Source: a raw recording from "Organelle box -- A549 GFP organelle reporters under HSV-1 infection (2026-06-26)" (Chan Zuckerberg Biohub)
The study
Live A549 human lung adenocarcinoma cells, each well carrying one GFP-tagged marker, are left uninfected or infected with mCherry-tagged herpes simplex virus 1 at MOI 3 and imaged on a spinning-disk confocal. With this marker there are 32 infected fields (wells B4, C4) and 9 uninfected fields (well A4).

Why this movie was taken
It is one infected field of a systematic collection, not chosen for what it shows, and may be uneventful. Top left: GFP-tagged ACTB (actin cytoskeleton), a maximum projection that may not span the cells' whole depth. Top right: label-free phase reconstructed from brightfield, one plane. Bottom left: viral mCherry, which fills infected cells, one plane. Bottom right: Hoechst (DNA), one plane. Seven frames, at 0, 3, 6, 9, 12, 15 and 18 h after virus was added; 0.352 µm per pixel. Cells can move, divide or detach unseen between frames. Fluorescence is shown at fixed contrast with gamma 0.7; the brightest parts can saturate. No correction for bleaching, drift or focus. Fields of one well may overlap and are not independent replicates.

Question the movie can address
What, if anything, changes in the actin signal, cell shape, viral mCherry and DNA stain over 18 h, and how does this compare with uninfected fields?

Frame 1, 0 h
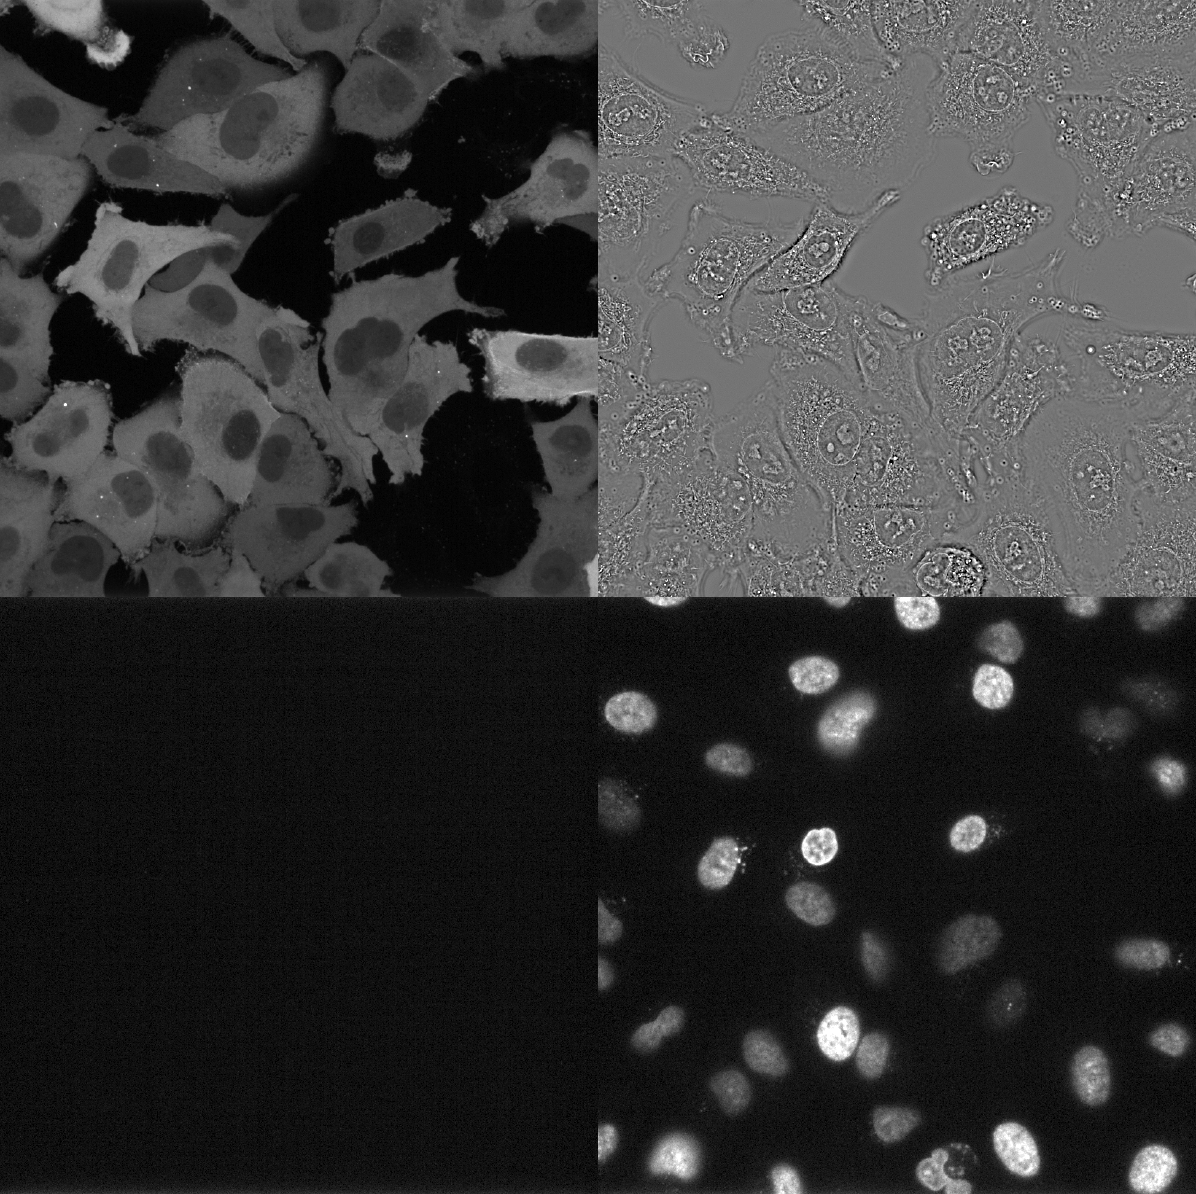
These A549 cells are flat, motile lung epithelial cells. They hold their shape by cycling actin between soluble monomer and filaments, which form a cortex under the membrane, protrusions at free edges and cables anchored to adhesions. At 0 h they look like a living, uninfected sub-confluent sheet: cells bordering the gaps carry spiky, ruffled margins and tapered tails, signs of active edges or recent retraction. GFP-ACTB is mostly diffuse in the cytoplasm, dimmer in nuclei and only modestly enriched at edges. Much of the tagged actin is therefore probably unpolymerised, and filament changes may be under-reported. Its level differs between cells, and a few flat cells carry none that can be seen, so part of what looks like a gap in GFP is occupied. Each cell is best compared with itself.

HSV-1 delivers its genome to the nucleus, where it is transcribed, copied and packaged into capsids. In other work, infection reorganises actin, rounds cells and pushes host chromatin to the nuclear rim. Viral mCherry is still at background, as expected before viral genes are expressed. Most nuclei are smooth ovals with textured Hoechst staining, and phase shows prominent nucleoli. One rounded cell at the lower edge already has a lobed nucleus with small Hoechst specks beside it. An abnormal division or a sick cell could give this; it is too early to blame viral replication, and death is not established. The experiment asks how mCherry onset relates to changes in actin, shape and DNA.

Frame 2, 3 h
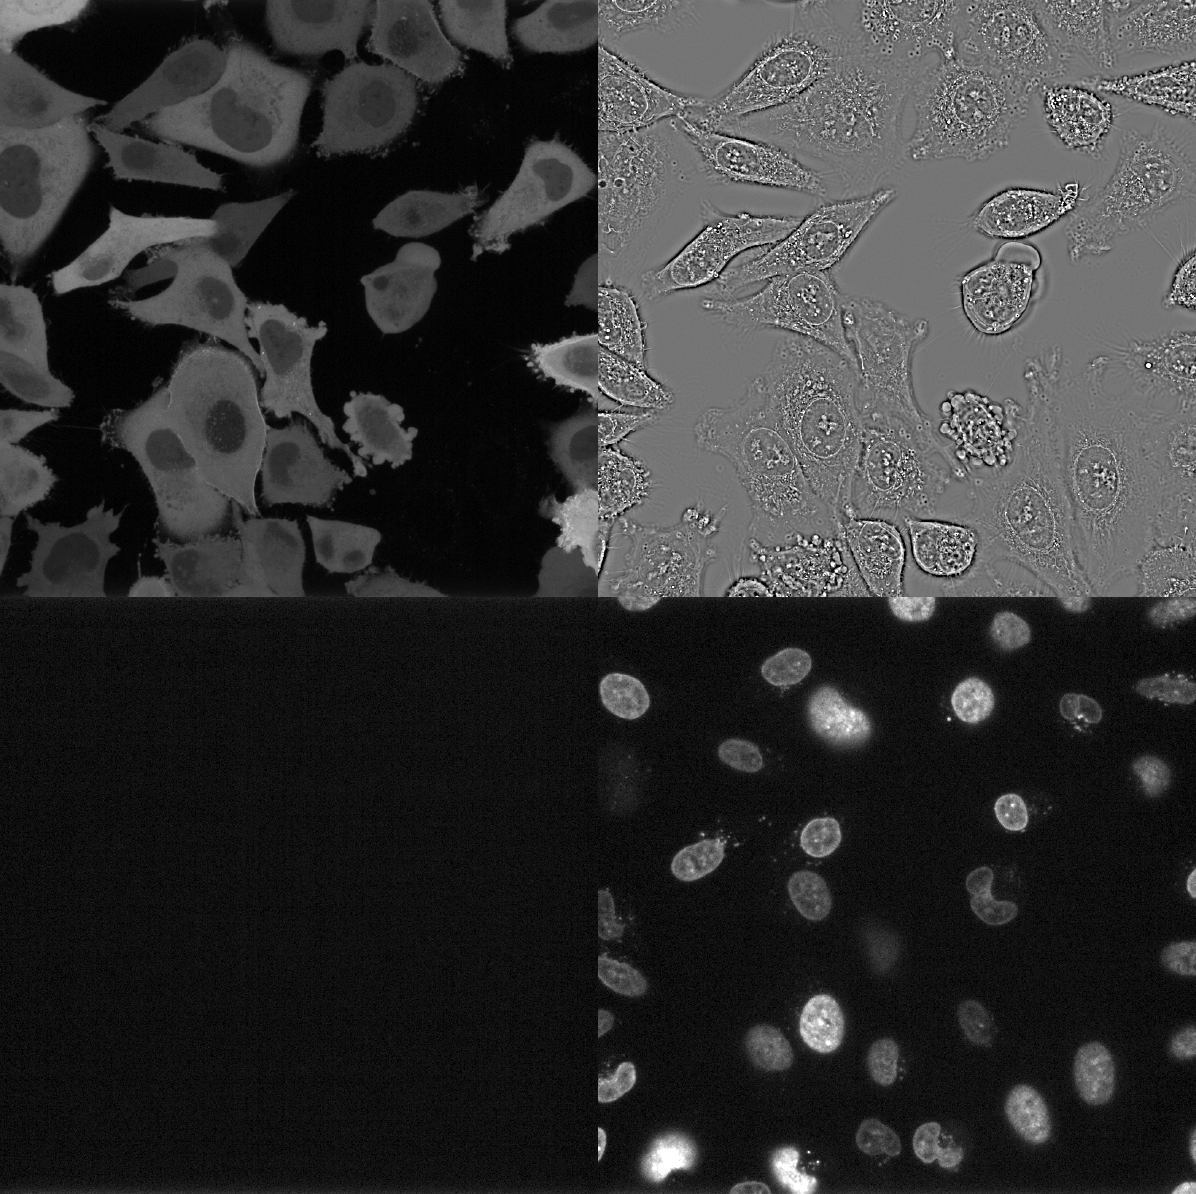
Several cells have pulled in their adherent margins and contracted, widening the gaps, before viral mCherry is detectable. The broad cell with a large lobed nucleus in the central cluster appears to have become compact, with one big smooth bleb and a horseshoe-shaped nucleus. Its probable former neighbour is covered in small blebs. Blebs form where myosin-driven pressure pushes membrane off a weakened or detached actin cortex. GFP-ACTB fills them diffusely, as expected of soluble actin. The small-blebbed cell keeps an oval, unfragmented nucleus, so apoptosis is not established.

The area covered by GFP-positive cells falls from about 68% to 52% of the field, and falls likewise in two other infected fields, whereas in three uninfected fields cells stay flat and their cover rises over the same 3 h. Imaging light and ordinary motility therefore do not explain the contraction. It probably follows from exposure to virus, through incoming virions or early viral proteins that disturb adhesion and cortical tension, although something else in the inoculum could contribute because it is not stated whether the control well was mock-treated.

Several nuclei show smoother interiors with a sharper Hoechst rim. The same shift appears in the other infected fields and not in the uninfected ones, so it is probably an early chromatin change, with flattening or focus still possible.

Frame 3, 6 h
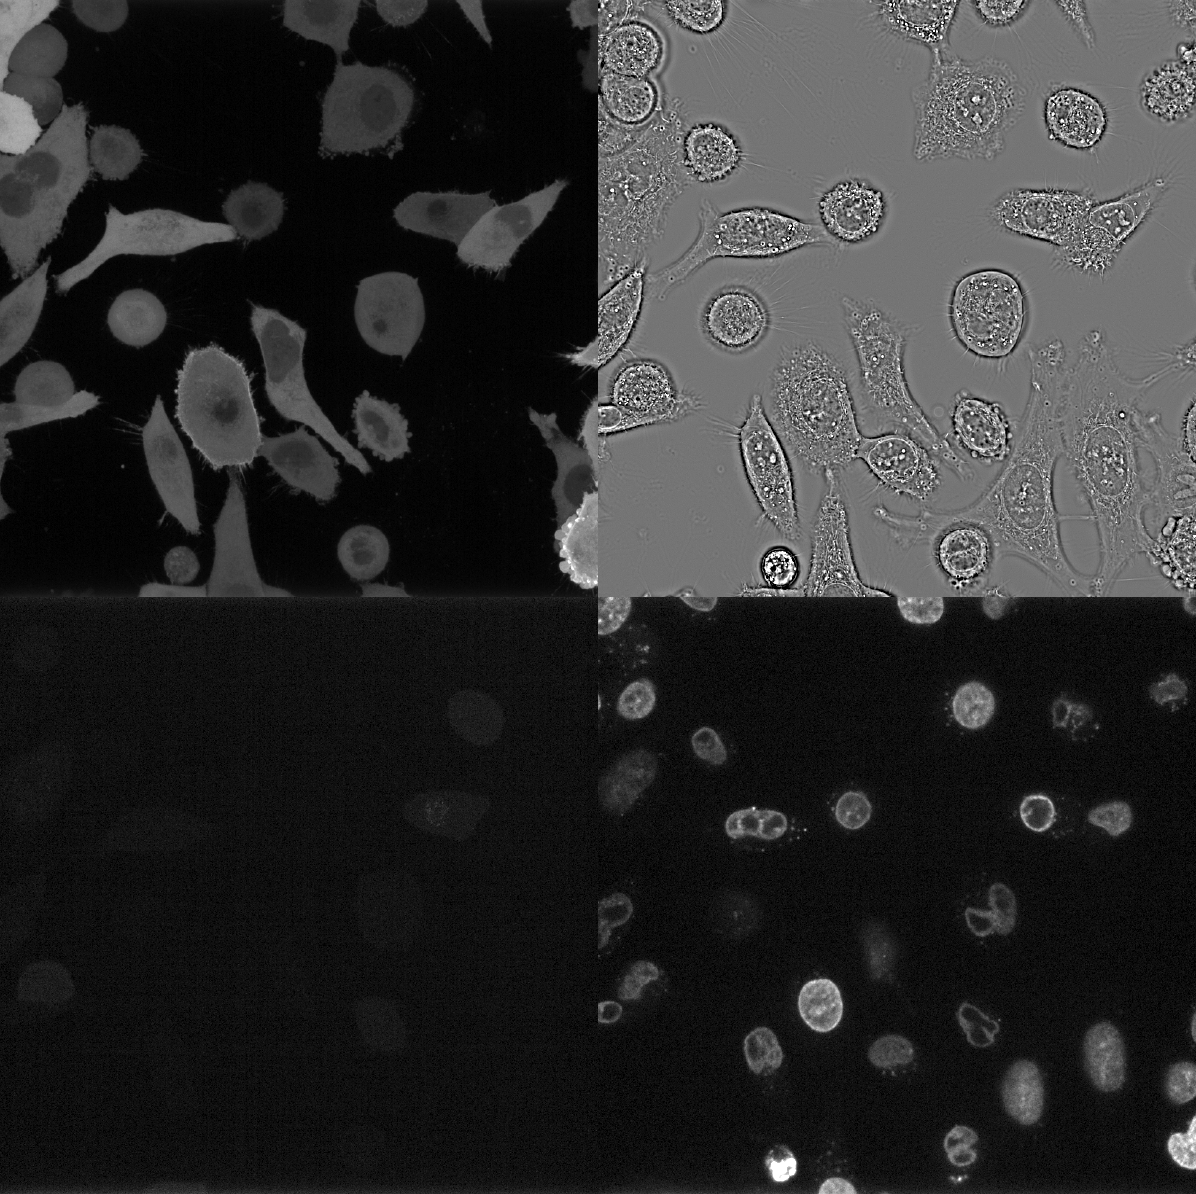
Infection is now becoming visible: faint viral mCherry appears in a minority of cells, including the spindle-shaped cell bright for GFP-ACTB and the two that blebbed at 3 h. One mCherry-positive cell also has puncta within its nucleus, where Hoechst has changed from a textured oval to a thin rim. Several other positive nuclei show rims around Hoechst-poor spaces, as expected if replication compartments push host chromatin outward; in Vero cells such compartments enlarge from about 4 h (PMC6832731). About a fifth of measured nuclei are now brighter at the rim than the centre, against at most one nucleus in each of three uninfected fields, which favours real chromatin change over focus.

The sheet has meanwhile broken up into rounded or spindle-shaped cells, and GFP-positive cells cover only about 31% of the field. Fine radial fibres around many suggest retraction with some adhesions still held. The large bleb is gone, so its cell has probably rebuilt cortex there. One broad cell strengthens its spiky GFP-ACTB margin, but most signal stays diffuse.

Flat cells without detectable mCherry keep more evenly filled nuclei, yet some rounded cells also lack clear mCherry. Uninfected fields at this time have spread further rather than broken up, so infection probably drives most of the contraction, including in cells whose reporter is still too weak to see. In other work on fibroblasts, the viral shutoff nuclease lowers expression of integrin-adhesion genes within 8 h (PMC7925104), one plausible route to weakened adhesion. One shrunken cell with condensed DNA is probably dying.

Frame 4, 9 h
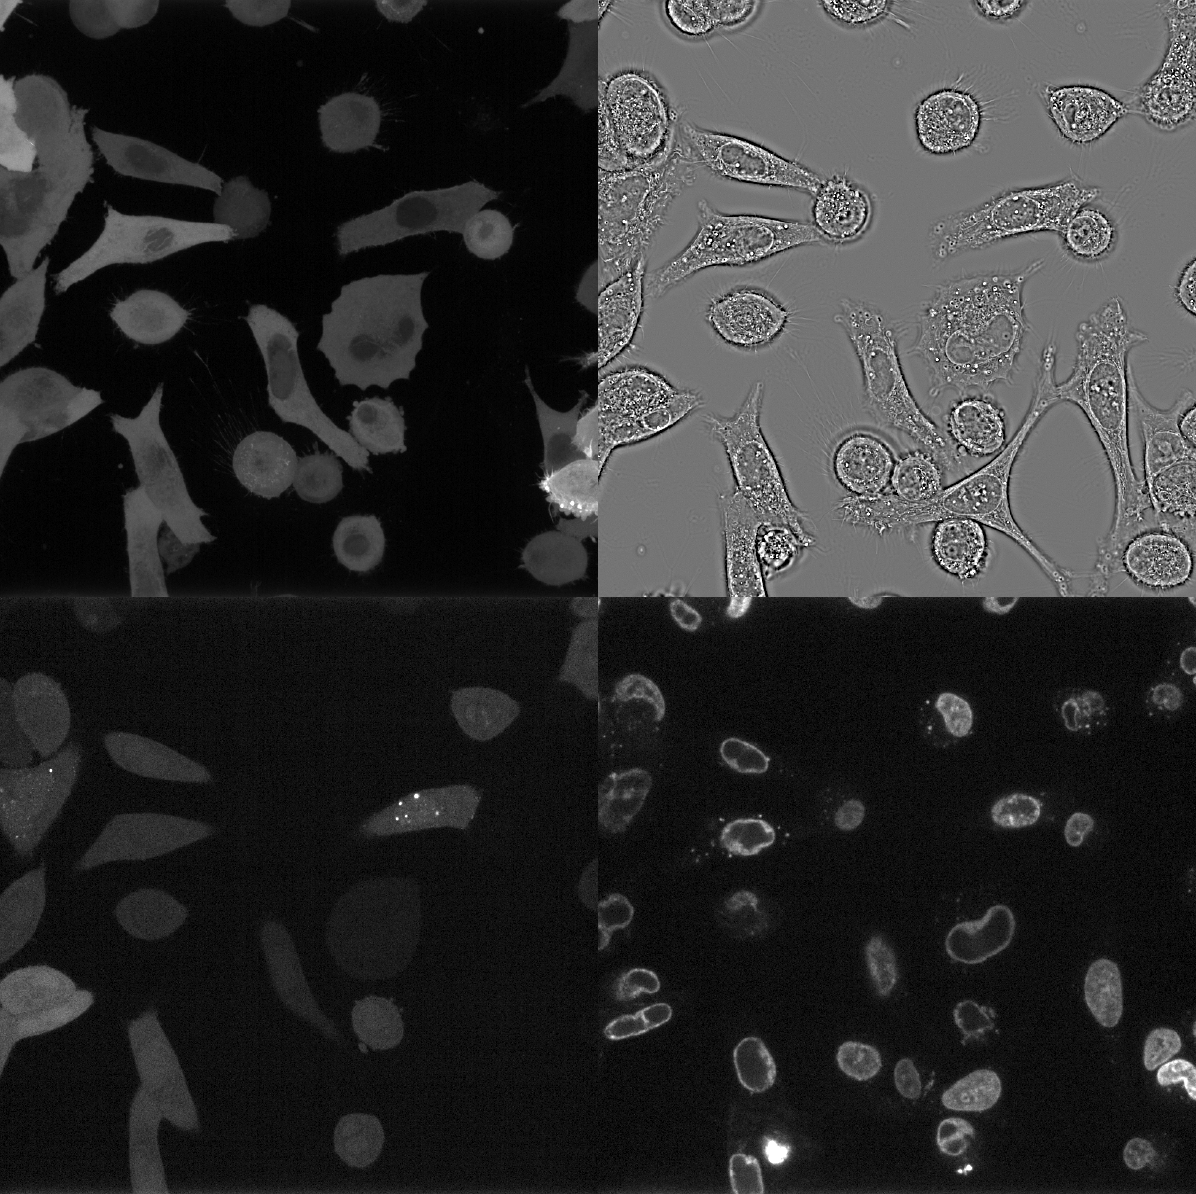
Viral gene expression is spreading: most cells on one side of the field now carry mCherry, and cells positive at 6 h are brighter. The cell with nuclear puncta now has about five larger, brighter ones, all within the outline of its nucleus and mostly near the rim, with only weak specks outside; whether these are viral assemblies or aggregates is unclear. More positive nuclei, including the broad cell's kidney-shaped one, have smooth Hoechst rims around depleted interiors, consistent with enlarging replication compartments. About half the measured nuclei are now rim-bright, a pattern almost absent from uninfected fields.

Contraction does not track mCherry level. Several positive cells have re-spread from rounded to spindle or broad, scalloped shapes, so their actin and adhesions still work. Meanwhile, the spiky-margined cell and two other mCherry-negative cells have rounded; the first trails retraction fibres. Its spiky margin was therefore probably the onset of retraction. Two flat cells without GFP-ACTB or mCherry have also drawn in, leaving long tethers. In uninfected fields most cells stay flat, and the clearly round ones are mainly in mitosis with condensed chromosomes, whereas these round cells have interphase nuclei. Rounding here therefore probably belongs to the response to virus, starting before detectable mCherry and partly reversible.

GFP-ACTB remains mostly diffuse. Streaks across the bright spindle cell's nucleus could be nuclear actin or cytoplasm in envelope folds.

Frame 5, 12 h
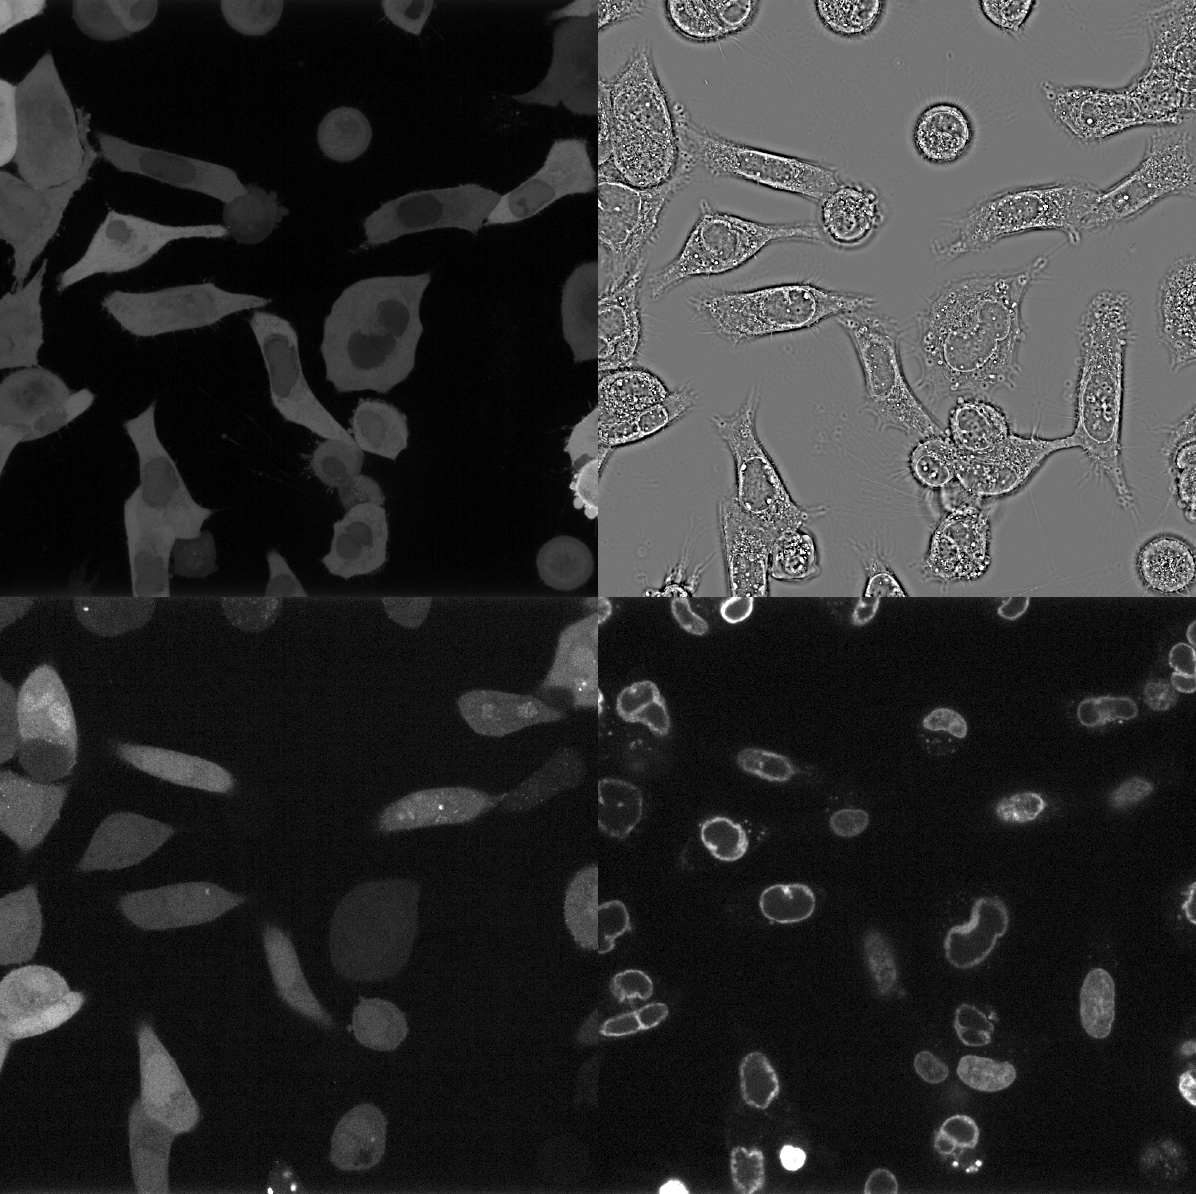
Infected cells are moving deeper into the viral programme while still able to re-spread. Viral mCherry brightens in most positive cells, and in two near opposite upper corners it concentrates in patches over the nucleus, where Hoechst forms rims around depleted spaces. These may be replication or assembly sites, depending on which viral protein carries the tag. The earlier puncta have become fewer while that cell's diffuse signal rose, so they were not a steadily growing structure, though focus could contribute.

The rounded, lens-shaped positive cell has spread into a spindle just as its nucleus shows a large cleared interior, and a round cell beside the puncta cell has elongated with only faint mCherry. Actin-driven spreading thus survives nuclear remodelling, supporting a reversible rounding phase. By contrast, two mCherry-negative rounded cells remain contracted: one has lost its radial fibres, the other blebs.

GFP-ACTB stays diffuse, but the kidney-shaped nucleus excludes it over a larger area. The spindle cell's nuclear streaks are gone, arguing against stable nuclear actin bundles.

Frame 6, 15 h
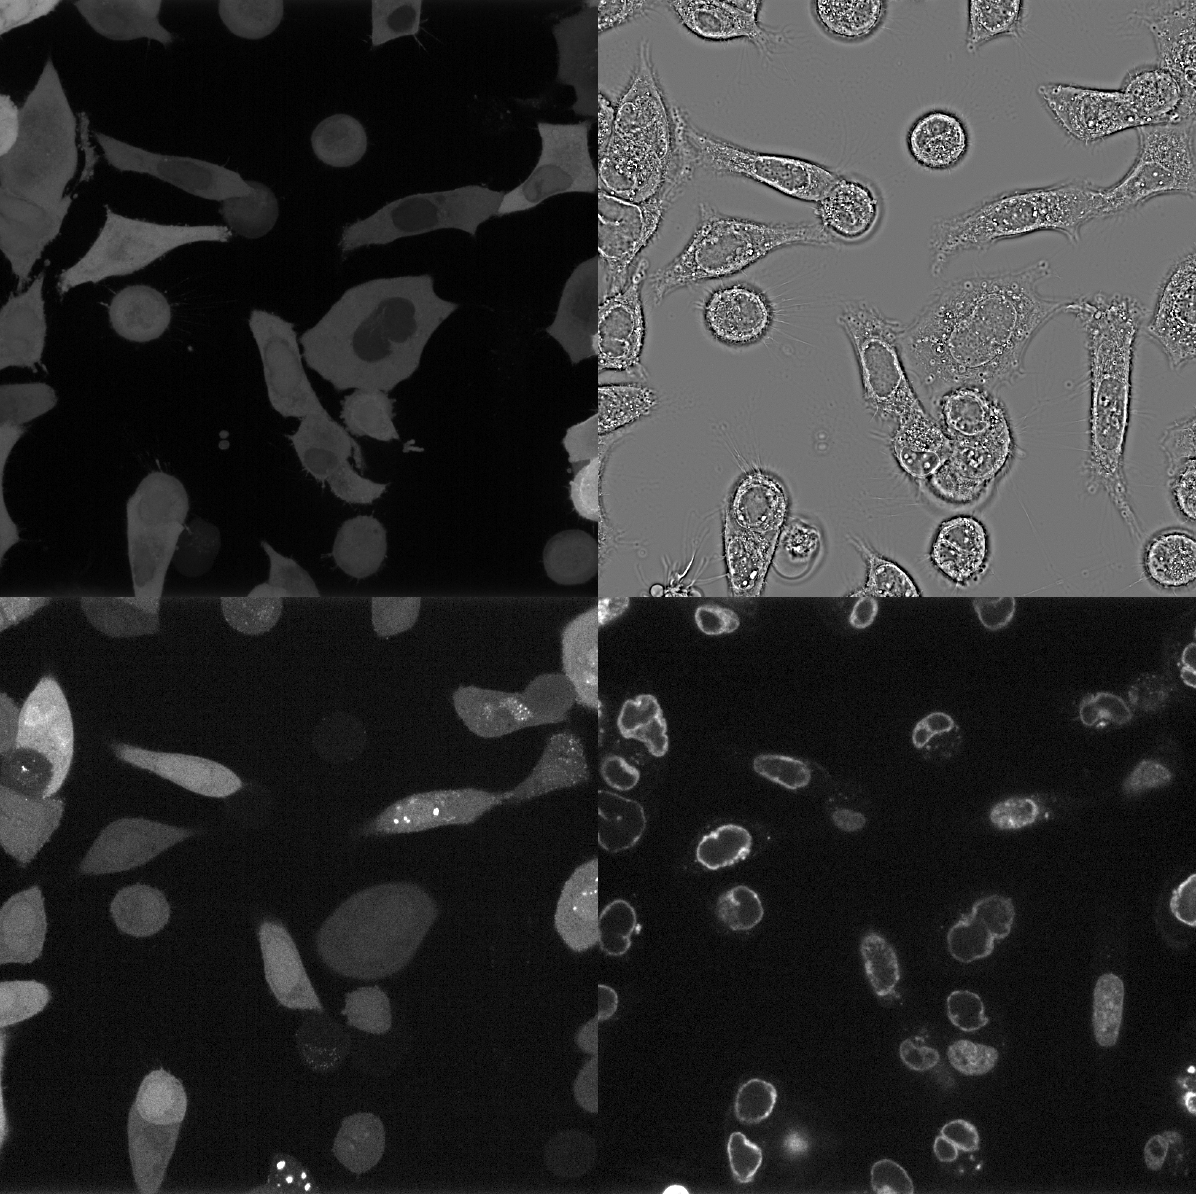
Infection is reaching late-responding cells, while some cells that had re-spread contract again. The lens-shaped cell that became a spindle at 12 h is now round, with radial fibres still anchored; its intact Hoechst rim argues against mitosis. A positive neighbour lower in the field has also rounded. Rounding can thus recur well after mCherry onset, probably when cortical tension outweighs weakening adhesion.

The isolated round cell gains faint mCherry as its nucleus changes from filled to rimmed and cleared, so contraction preceded detectable reporter there. The blebbing cell has smoothed, suggesting its cortex resealed, and a trace of mCherry is now measurable in it while its nucleus is still filled, so the order of chromatin change and reporter differs between cells. The kidney-nucleus cell instead spreads wider as its mCherry rises, so shape still varies between infected cells.

Bright puncta return in the original puncta cell, and another cell's nuclear patches become granular, suggesting viral protein is regrouping. One spindle without detectable mCherry keeps a filled nucleus, but it has narrowed from the broad, flat cell it was at 6 h and carries no visible GFP-ACTB. It is thus a comparison for chromatin only, not an uncontracted or actin control. GFP-ACTB shows no shared filament change.

